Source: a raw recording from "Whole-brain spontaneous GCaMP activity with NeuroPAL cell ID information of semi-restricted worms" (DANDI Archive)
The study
The authors image nearly all head neurons of young adult C. elegans in 3D, without stimulation, while each worm is semi-restricted in a microfluidic device. They study how spontaneous activity is distributed over identified neurons. Cells are tracked with 3DeeCellTracker and identified from NeuroPAL colours in a separate image.

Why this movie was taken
It is one recording of several worms, collected for that survey and not chosen for any event. It shows worm 231013_03, NeuroPAL strain KDK92. Left: GCaMP in neuronal nuclei, brighter when calcium rises. Right: the same field in the red channel, TagRFP-T, a calcium-insensitive reference for nuclear position and movement. Spinning-disk confocal; each frame is a maximum projection of 25 planes 1.5 µm apart, so depth is lost and nuclei can overlap. The 200 frames, about 0.6 s apart, cover 0 to 119.2 s of the clip (raw frames 774-973 of 1646). Pixels are 0.32 µm; no scale bar or clock. Contrast is fixed separately for each panel (gamma 0.7). Motion and bleaching are not corrected; the view may be rotated or mirrored. No neuron is labelled by name.

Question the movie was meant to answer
Which head nuclei, if any, change in GCaMP brightness without a stimulus, when, and can such changes be told apart from movement seen in the red channel?

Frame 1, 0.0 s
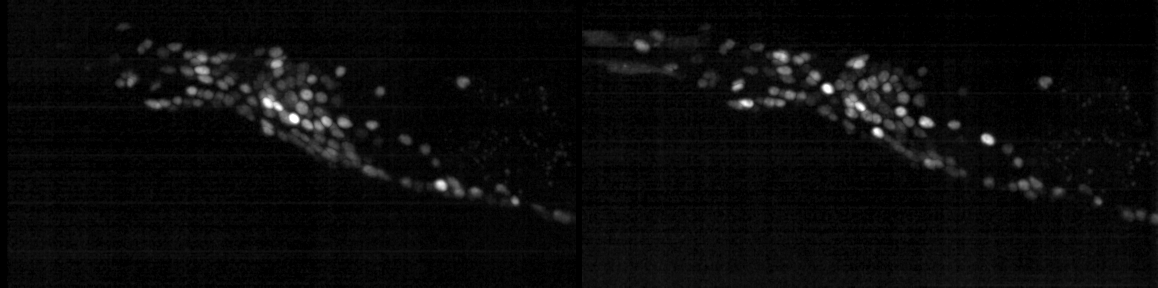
The nervous system of an adult C. elegans head is idling without a stimulus, and the recording asks which of its neurons become active on their own. Nuclei probably of the anterior ganglion lie toward the nose. Behind them the denser lateral, dorsal and ventral ganglia crowd around the nerve ring, the unlabelled neuropil where most of their synapses form. A file of nuclei trails away along the ventral side, probably the retrovesicular ganglion and start of the ventral nerve cord, while the faint specks beyond are probably autofluorescent gut granules.

Most of these neurons are known to signal with graded potentials. Depolarization opens voltage-gated calcium channels, and the calcium that reaches the nucleus brightens GCaMP with some delay. Coupled groups, such as the forward and backward command circuits, often rise and fall together over seconds to tens of seconds, even in immobilized worms.

At this moment GCaMP is uneven: a few neighbouring nuclei in the main ganglia and one in the ventral file far outshine the rest. TagRFP-T is brightest in largely different nuclei, so reporter abundance or position alone is unlikely to explain the pattern. Those cells may hold high calcium, but one frame cannot separate activity from strong GCaMP expression; only change against a steady reference can.

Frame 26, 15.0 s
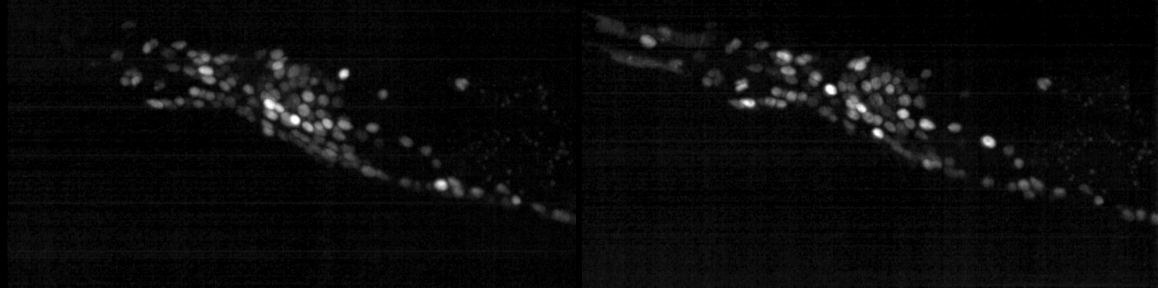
One neuron at the dorsal rear edge of the main ganglia has already had two active bouts without any stimulus. Its GCaMP doubles in about a second at 4.2-4.8 s, loses roughly two-thirds of that rise by 12.6 s, then jumps again at 13.2-13.8 s, leaving it among the brightest cells at 15 s. Its TagRFP-T stays weak, so it has not simply moved into better view. Fast rises and slower falls fit brief depolarizations that open voltage-gated calcium channels, followed by clearance; synaptic input or intrinsic activity could drive them.

Each rise comes at, or one frame before, a nose swing of about 2 µm: ventral at about 5 s, dorsal at 13.2-14.4 s. The calcium leads slightly and the swings oppose each other, so refocusing is an unlikely cause. The neuron could help move the head or share a command with it; two coincidences cannot show which.

A large nucleus in the dorsal ganglion also brightens slowly from about 10 s, and one beside the nerve ring from about 13 s. Most others change little. The brightest cells sit at the display ceiling, so their apparent steadiness says little about their calcium.

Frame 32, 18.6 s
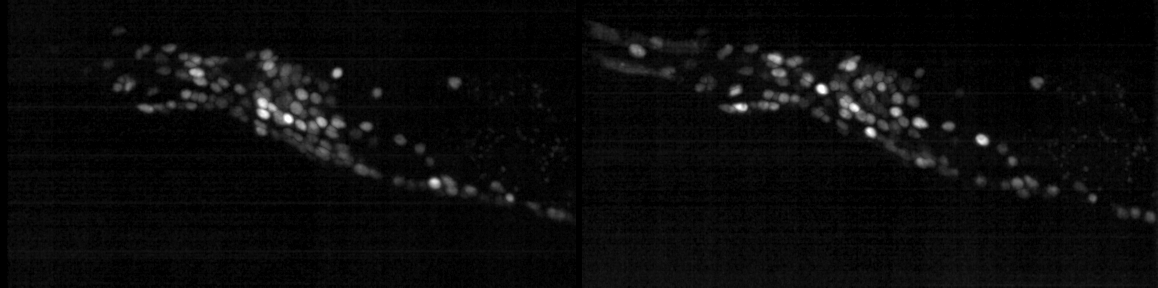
A second neuron is becoming active spontaneously, at the ventral front edge of the main ganglia beside the nerve ring. Its GCaMP starts up at about 13 s, climbs steeply until 17 s, and by 18.6 s rivals the persistently bright nucleus touching it, while its TagRFP-T stays level. Calcium entry is therefore more likely than refocusing. The graded climb fits sustained depolarization, smoothed by GCaMP kinetics and by calcium reaching the nucleus.

The bright neighbour does the opposite, dimming by about a tenth, as do the nucleus behind it and the bright cell far away in the ventral file. That distant match makes simple overlap a poor explanation, and hints at a small group whose calcium falls together while the second neuron rises. The large dorsal nucleus reaches the top of a modest bout at 16-17 s.

Meanwhile the dorsal rear neuron is fading from its peak but remains bright, probably because calcium is being pumped out faster than it enters. The head slides slightly noseward in both channels. Most other neurons change little.

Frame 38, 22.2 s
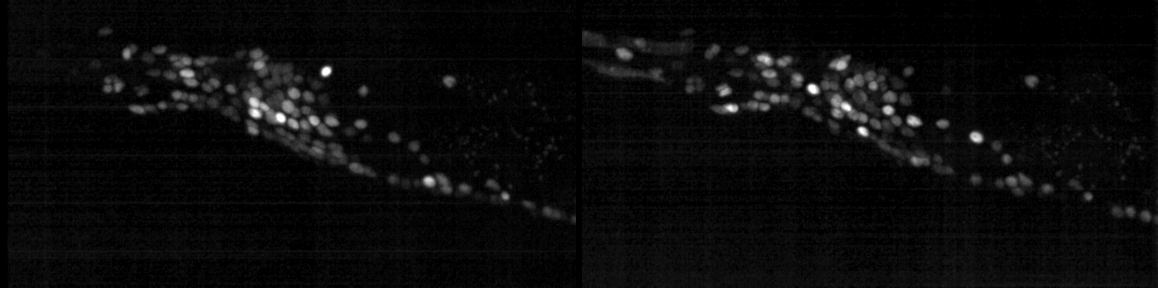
The dorsal rear neuron has entered its third active phase: its calcium, which had been declining, climbs again between 20.4 and 21.6 s, until its nucleus is the brightest in GCaMP at 22.2 s. Its TagRFP-T stays weak, so movement into focus cannot easily explain the rise. The three rises are about 8 s apart and each starts before calcium is fully cleared. Renewed synaptic input or an intrinsic rhythm could each produce this, and three rises are too few to establish a rhythm.

The second neuron, beside the nerve ring, stays bright, with no clear further rise. It and the dorsal rear cell are now high together. The bright cell touching it and the one in the ventral file remain slightly dimmed, so the opposition hinted at earlier persists.

The head slides noseward in both channels, abruptly after 21.6 s and farther than the ventral file, so the tissue is deforming, perhaps through muscle activity. The dorsal rear calcium again rose just before this acceleration, a third coincidence with head movement that strengthens a link without showing its direction.

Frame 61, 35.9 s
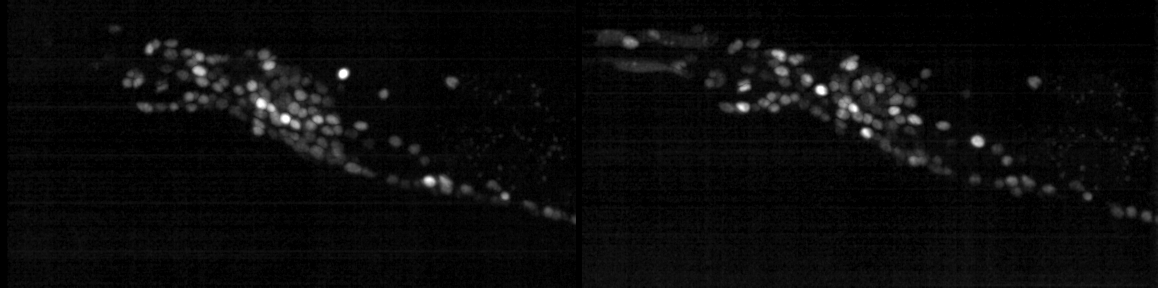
A small group of neurons regains calcium together as the neuron beside the nerve ring ends its bout. That cell's GCaMP falls from about 22 s and is low by 29 s, probably because it repolarized and pumps cleared the calcium. Between 22 and 25 s the bright nucleus touching it and the one behind it recover, and in the distant ventral file the bright cell rises by almost half and its neighbour nearly doubles. TagRFP-T shows no matching change. Such separated cells moving together, opposite to the fading neuron, fit a shared input and not overlapping nuclei. The head was completing its noseward slide, so a link with forward drive is possible but unproven.

The dorsal rear neuron dips, then has a fourth bout at 31.7-33 s while the head is nearly still. This rise precedes by about a second a retraction of about 10 µm at the nose between 33.5 and 35.9 s, with the ventral file barely moving, probably through muscle contraction.

As the head retracts, a nucleus just ahead of the bright neighbour brightens about fourfold, and one in the middle of the ganglia more weakly. TagRFP-T there changes only slightly, so calcium entry is more likely than movement into view.

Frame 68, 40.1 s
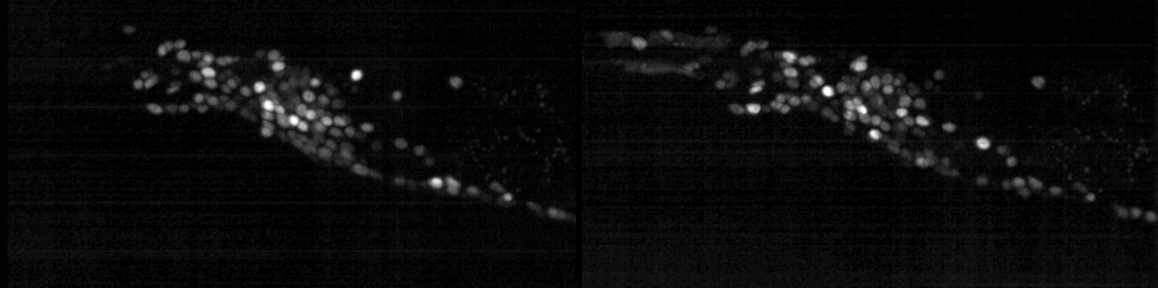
The neuron just ahead of the bright cell beside the nerve ring is still filling with calcium. Its nucleus keeps brightening in GCaMP after the retraction, with most of the rise done by 38.3 s. The head was then nearly still, and the next rearward slide came mainly between 38.3 and 38.9 s, so movement alone does not explain the rise. Sensory feedback from the retraction or a shared command might drive it; one coincidence cannot show which.

Two other rises gather pace from about 38 s, in the nucleus in the middle of the main ganglia that stirred during the retraction and in a compact one nearer their dorsal rear edge. Both overlap the slide, but their TagRFP-T barely changes, so depolarization is likely.

The group that had regained calcium together now gives some of it up. The bright ventral-file cell and the nucleus behind the bright neighbour fade by about 15% while these three neurons climb. That looks like a modest shift of balance between two sets of cells accompanying the retraction. The dorsal rear neuron stays very bright, only starting to ease by 40.1 s, and most others change little.

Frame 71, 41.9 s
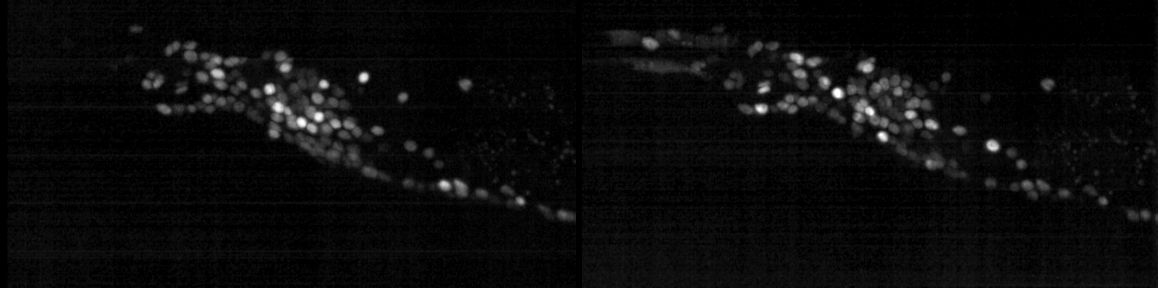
Two neurons in the main ganglia, one in their middle and one nearer the dorsal rear edge, are becoming clearly active. Their GCaMP keeps climbing from 40.1 to 41.9 s, the middle one until it approaches the persistently bright cells. TagRFP-T shows no obvious matching increase, and adjacent nuclei stay nearly level, so calcium entry explains both rises better than changed overlap or focus.

A gradual rise over several seconds fits maintained graded depolarization, smoothed by the sensor and the nuclear calcium delay. The two cells may share an input or be electrically coupled, but similar timing alone cannot show it.

The worm still slides rearward, slowing by 41.9 s. Ganglia and ventral file now move by similar amounts, suggesting bodily displacement rather than the earlier head retraction. Motor or sensory signals linked to movement could drive these neurons. The dorsal rear neuron does not follow them; it is bright but has lost about a fifth of its peak signal. The bright ventral-file cell keeps fading too, continuing the shift away from its group, while the neuron just ahead of the bright cell beside the nerve ring has levelled off.

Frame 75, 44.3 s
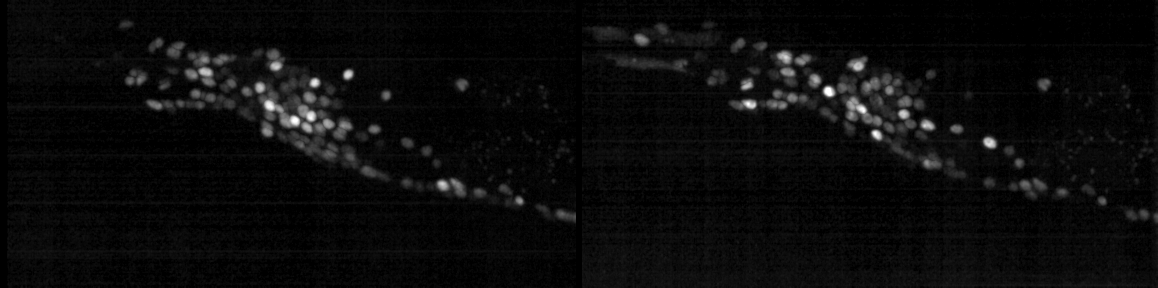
The active set has passed its peak as the worm reverses its movement. The middle neuron tops out at about 43 s and has already lost roughly 15% by 44.3 s, the neuron just ahead of the bright cell beside the nerve ring has lost about a quarter, and the dorsal rear neuron about a third since 36-37 s. Their TagRFP-T does not fall in step, so calcium clearance is more likely than focus or blur. The compact neuron nearer the dorsal rear edge lags, peaking at 43-44 s and nearly holding. Their short plateaus suggest depolarizations lasting seconds, each ending at its own time.

The worm pauses until about 42.5 s, then its head pushes noseward in both channels while the ventral file moves much less. The head is therefore probably re-extending by muscle action, undoing part of the earlier retraction. The dorsal rear cell began falling before this turn and the middle one just after it, so the reversal cannot be the common trigger, though loss of a retraction-related drive could contribute. No new neuron clearly activates.

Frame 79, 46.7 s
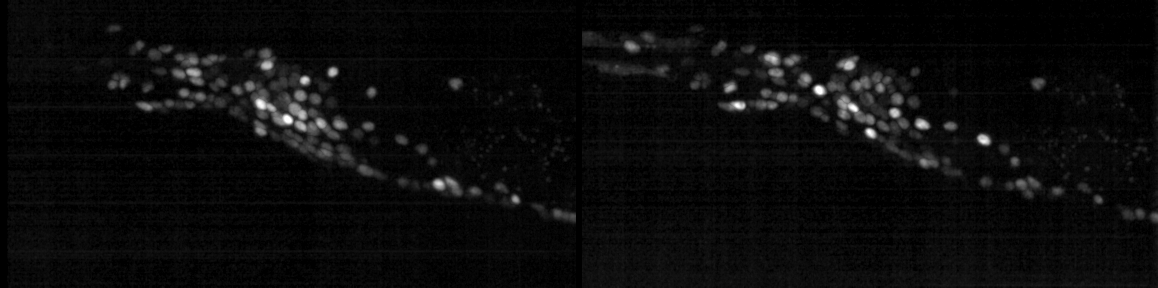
The set of neurons that rose with the retraction is standing down while the opposing group recovers. The nucleus just ahead of the bright cell beside the nerve ring and the neuron in the middle of the main ganglia lose GCaMP signal steadily, the first to less than half its peak and the second to just over half by 46.7 s. TagRFP-T shows no obvious matching loss. Both cells have probably repolarized, closing calcium channels while pumps remove calcium.

The neuron nearer the dorsal rear edge rose with the middle one but stays bright, with only slight dimming. Their divergence weakens the idea of tight electrical coupling, although they may share some input. The dorsal rear neuron is still fairly bright but has given up more than half of its rise.

Over the same interval the nucleus behind the bright cell beside the nerve ring and the bright ventral-file cell climb by about a tenth, reversing their earlier fade. The head keeps extending noseward, slowing after 45.5 s, while the ventral file moves less. The two groups have thus swapped direction twice as the head first retracted and then extended, which fits opposed motor-related states, although one cycle cannot establish that.

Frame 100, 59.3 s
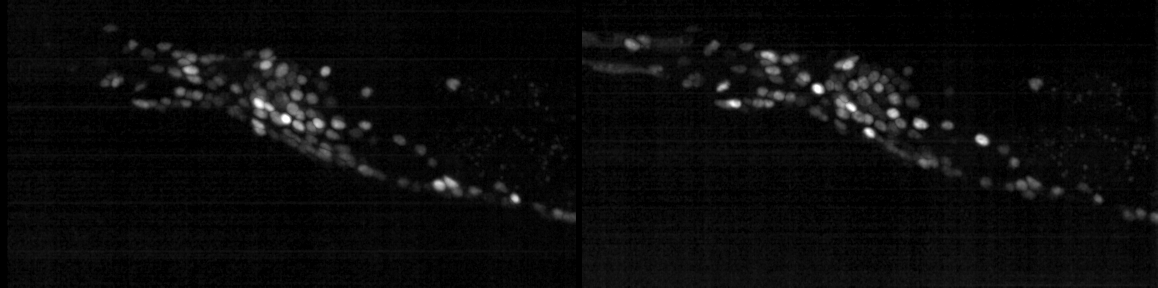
Activity passes between individual neurons while the head makes only small movements. The neuron nearer the dorsal rear edge of the main ganglia loses most of its elevated GCaMP signal by about 51-53 s. It outlasted its middle partner, but probably also repolarized and cleared its calcium. The dorsal rear neuron declines slowly too.

Beside the nerve ring, the second neuron has another bout half a minute after its first. It rises from about 48.5 s, peaks near 53 s and has lost more than half of that rise by 59.3 s. The middle neuron shows a smaller bump near 54 s. The nose swings dorsally by about 2 µm at 49.7-51.5 s. The second neuron's first bout also began around a dorsal swing, so it may have a role in, or sense, head bending; two cases are weak evidence.

A large nucleus in the dorsal part of the ganglia, which had a similar modest bout at 10-20 s, brightens from about 55 s and holds. Farther back, the second cell of the ventral-file pair and another small ventral-file nucleus climb steadily by more than half. TagRFP-T shows no obvious matching rise at these cells, so calcium entry is likelier than refocusing.

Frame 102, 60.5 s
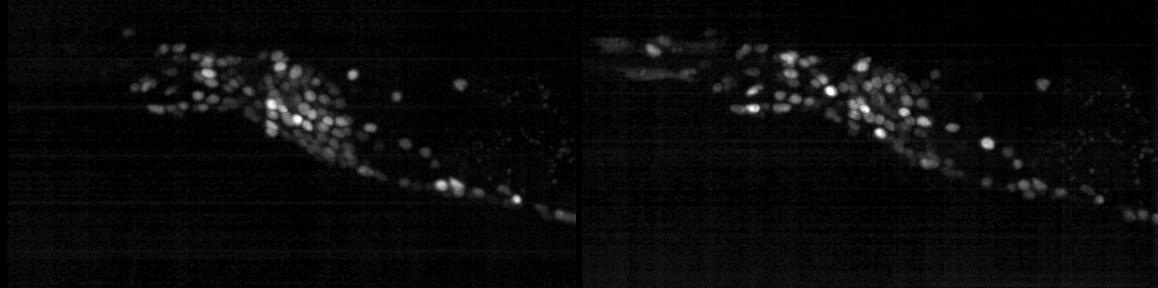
The worm is pulling its head back again, and the neuron in the middle of the main ganglia is probably starting another bout with it. In both channels the head nuclei shift toward the body, mostly after 59.3 s, while the ventral file moves less than 1 µm, so contraction of head or neck muscle is the likely cause. The tissue also shears: the dorsal rear neuron and the weaker nucleus behind it slide back about twice as far as the bright cells beside the nerve ring, farther than most of the anterior ganglion and nearly as far as the foremost nuclei. The dorsal rear nuclei may be coupled to a moving pharynx, or dorsal muscle may be shortening more; the projection cannot tell these apart.

The middle nucleus gains more than half in GCaMP between 59.3 and 60.5 s with level TagRFP-T, although changing overlap could still add to it. The large dorsal nucleus stays elevated. Its rise preceded this retraction, so the movement did not trigger it. The second neuron beside the nerve ring continues to fade. The dorsal rear neuron keeps similar GCaMP despite its large displacement.

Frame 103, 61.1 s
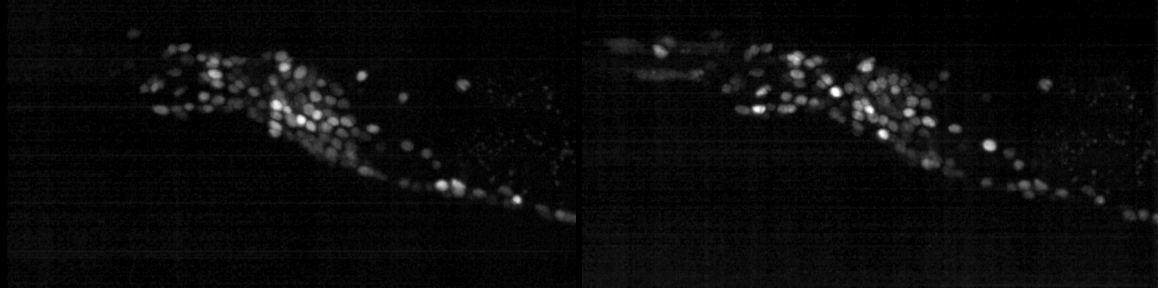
The middle neuron of the main ganglia is becoming active again as the head keeps retracting. It is the cell that rose around 40-42 s and fell as the head re-extended. Its GCaMP has climbed in successive frames since 59.3 s and has now about doubled, while the nuclei touching it hold level or dim slightly and TagRFP-T shows no matching rise. Calcium entry is therefore likely.

Both its large bouts have begun during rearward movement, making a link to the retraction command or to feedback from the movement more plausible. However, its smaller bump near 54 s came without a retraction, and two coincidences are not proof.

The anterior ganglion and the cells beside the nerve ring slide bodyward while the ventral file stays almost still, and the dorsal rear neuron again moves far, so muscle is probably still shortening the head. A fainter nucleus dorsal to the bright cell beside the nerve ring is brighter too. Its TagRFP-T changes far less, which favours a beginning calcium rise, but the step is small and shifting overlap could add to it.

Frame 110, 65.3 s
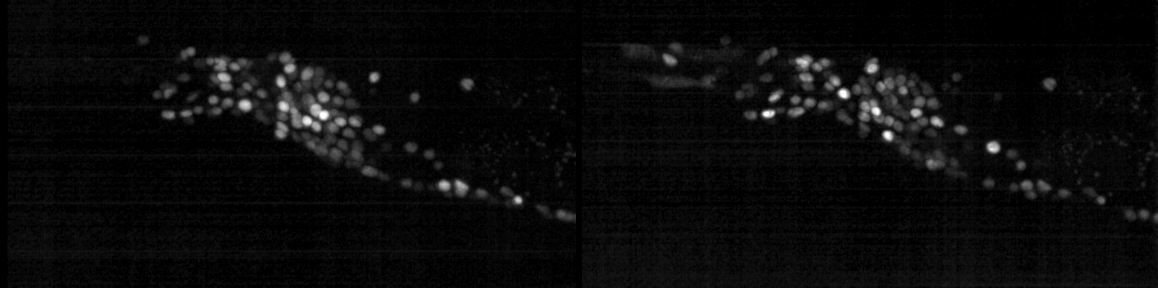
A broad change of brain state is under way around the head retraction: several neurons switch on as the previously bright set begins to lose calcium. The middle neuron of the main ganglia climbs until it is at the display ceiling by about 64 s, so its bout is sustained. The nucleus dorsal to the bright cell beside the nerve ring rises too, mostly by 63.5 s, and the larger nucleus touching the middle neuron starts up at about 63 s. At the ventral rear edge of the anterior ganglion another neuron starts at 61-62 s, during the retraction, and is about sixfold brighter by 65.3 s. TagRFP-T there rose less than twofold, and earlier, so overlap adds something but cannot explain the climb.

Meanwhile the two brightest main-ganglion cells, the nucleus behind one of them, and the bright ventral-file cell all fade by roughly 10-25%, with much smaller TagRFP-T changes. In immobilized worms, forward-active and reverse-active neurons are anticorrelated, and this signal reaches the ventral cord (PMC7014571). The pattern and the retraction fit a switch toward a backward command, but without identities that remains a guess, and movement feedback could contribute.

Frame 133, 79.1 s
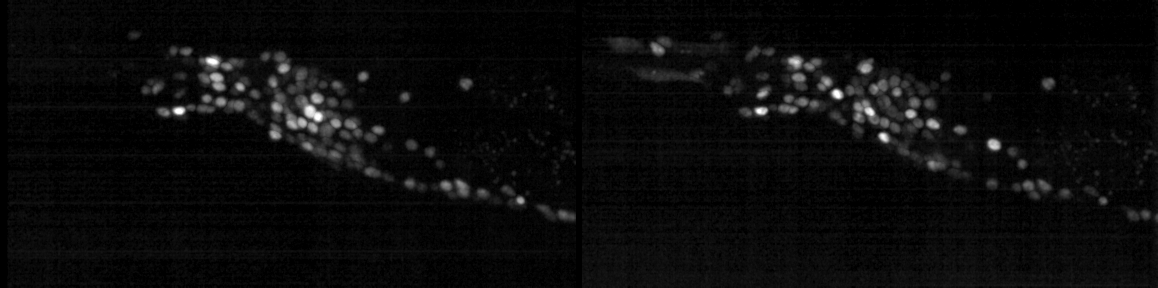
Two anterior-ganglion neurons, one near its dorsal edge and one near its ventral front edge, become strongly active together while the initially bright set runs down. GCaMP in both rises from about 64-65 s and is nearly at its peak by 71-73 s, and both stay bright. Their TagRFP-T changes by only about a tenth, and the head hardly moves until about 72 s, so sustained calcium entry is likely. Many anterior-ganglion classes have symmetric dorsal and ventral members, so these may be coupled partners or share input, but their identities are unknown.

The larger nucleus touching the bright middle neuron reaches its plateau by about 69-70 s, and other cells of the main and ventral ganglia strengthen more gradually. The neuron at the ventral rear edge of the anterior ganglion dims until it no longer stands out by 79.1 s.

The opposed group keeps losing calcium: the two brightest main-ganglion nuclei, the nucleus between them and the bright ventral-file pair all fade while their TagRFP-T stays comparatively steady. Their early brightness therefore reflected calcium, not just GCaMP expression. The switch persists with the head nearly still and as it later re-extends, so the active set does not simply track movement.

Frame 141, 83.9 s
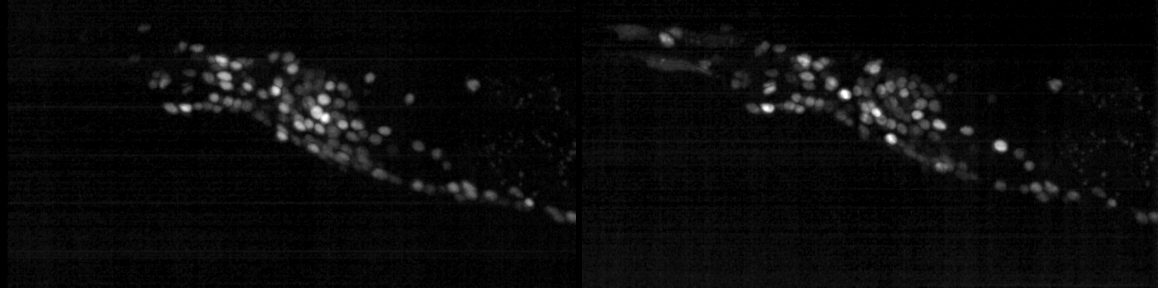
The two anterior-ganglion neurons that became strongly active together are now coming down together. GCaMP in both the dorsal and the ventral cell falls gradually from about 80 s, and by 83.9 s each has lost about a third of its signal, while TagRFP-T changes much less at both places. Calcium is therefore probably being cleared as both cells repolarize. Having risen and fallen at similar times, they are more plausibly coupled or sharing input, though one shared bout cannot tell which.

As they fade, the neuron at the front edge of the main ganglia that was active during the first retraction switches on again. Its nucleus was barely distinguishable until about 80 s, then brightens steadily past the cell touching it, with no comparable TagRFP-T rise, so calcium entry is likely. It stayed silent through the second and larger retraction, so retraction itself is not enough to drive it. The compact neuron nearer the dorsal rear edge, its companion in that earlier episode, also begins to rise.

Head and ventral file slide slowly rearward together, suggesting bodily displacement. Such bodily sliding also occurred in the earlier episode, so a link with it is possible. Most other neurons stay nearly level.

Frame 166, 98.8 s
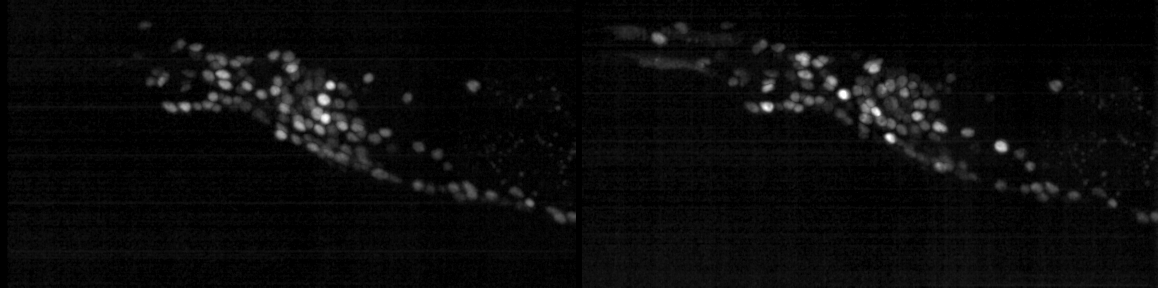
The active set is changing hands again. The compact neuron nearer the dorsal rear edge of the main ganglia, active before at 40-50 s, brightens in GCaMP until about 90 s and stays bright to 98.8 s. A large nucleus beside it, not the large dorsal one that was active at 55-65 s, strengthens slowly throughout the interval. TagRFP-T shows no obvious matching rises, so both probably have sustained calcium entry, perhaps from shared input.

Meanwhile the neuron at the front edge of the ganglia falls to about half its peak between 86 and 92 s, then settles at a lower plateau. The dorsal anterior-ganglion neuron keeps declining throughout, whereas its ventral partner stops falling at about 86 s and holds more than half its peak. The two therefore shared a rise but not a common end, which argues against tight coupling. In the middle of the ganglia, the larger of two touching bright nuclei fades gradually while its partner stays bright, so they are not locked together. The cells that were brightest at the start approach a low, steady level.

Head and ventral file shift noseward together by 91 s and later drift back. The two dorsal cells stay bright through that reversal, so their calcium does not simply follow position.

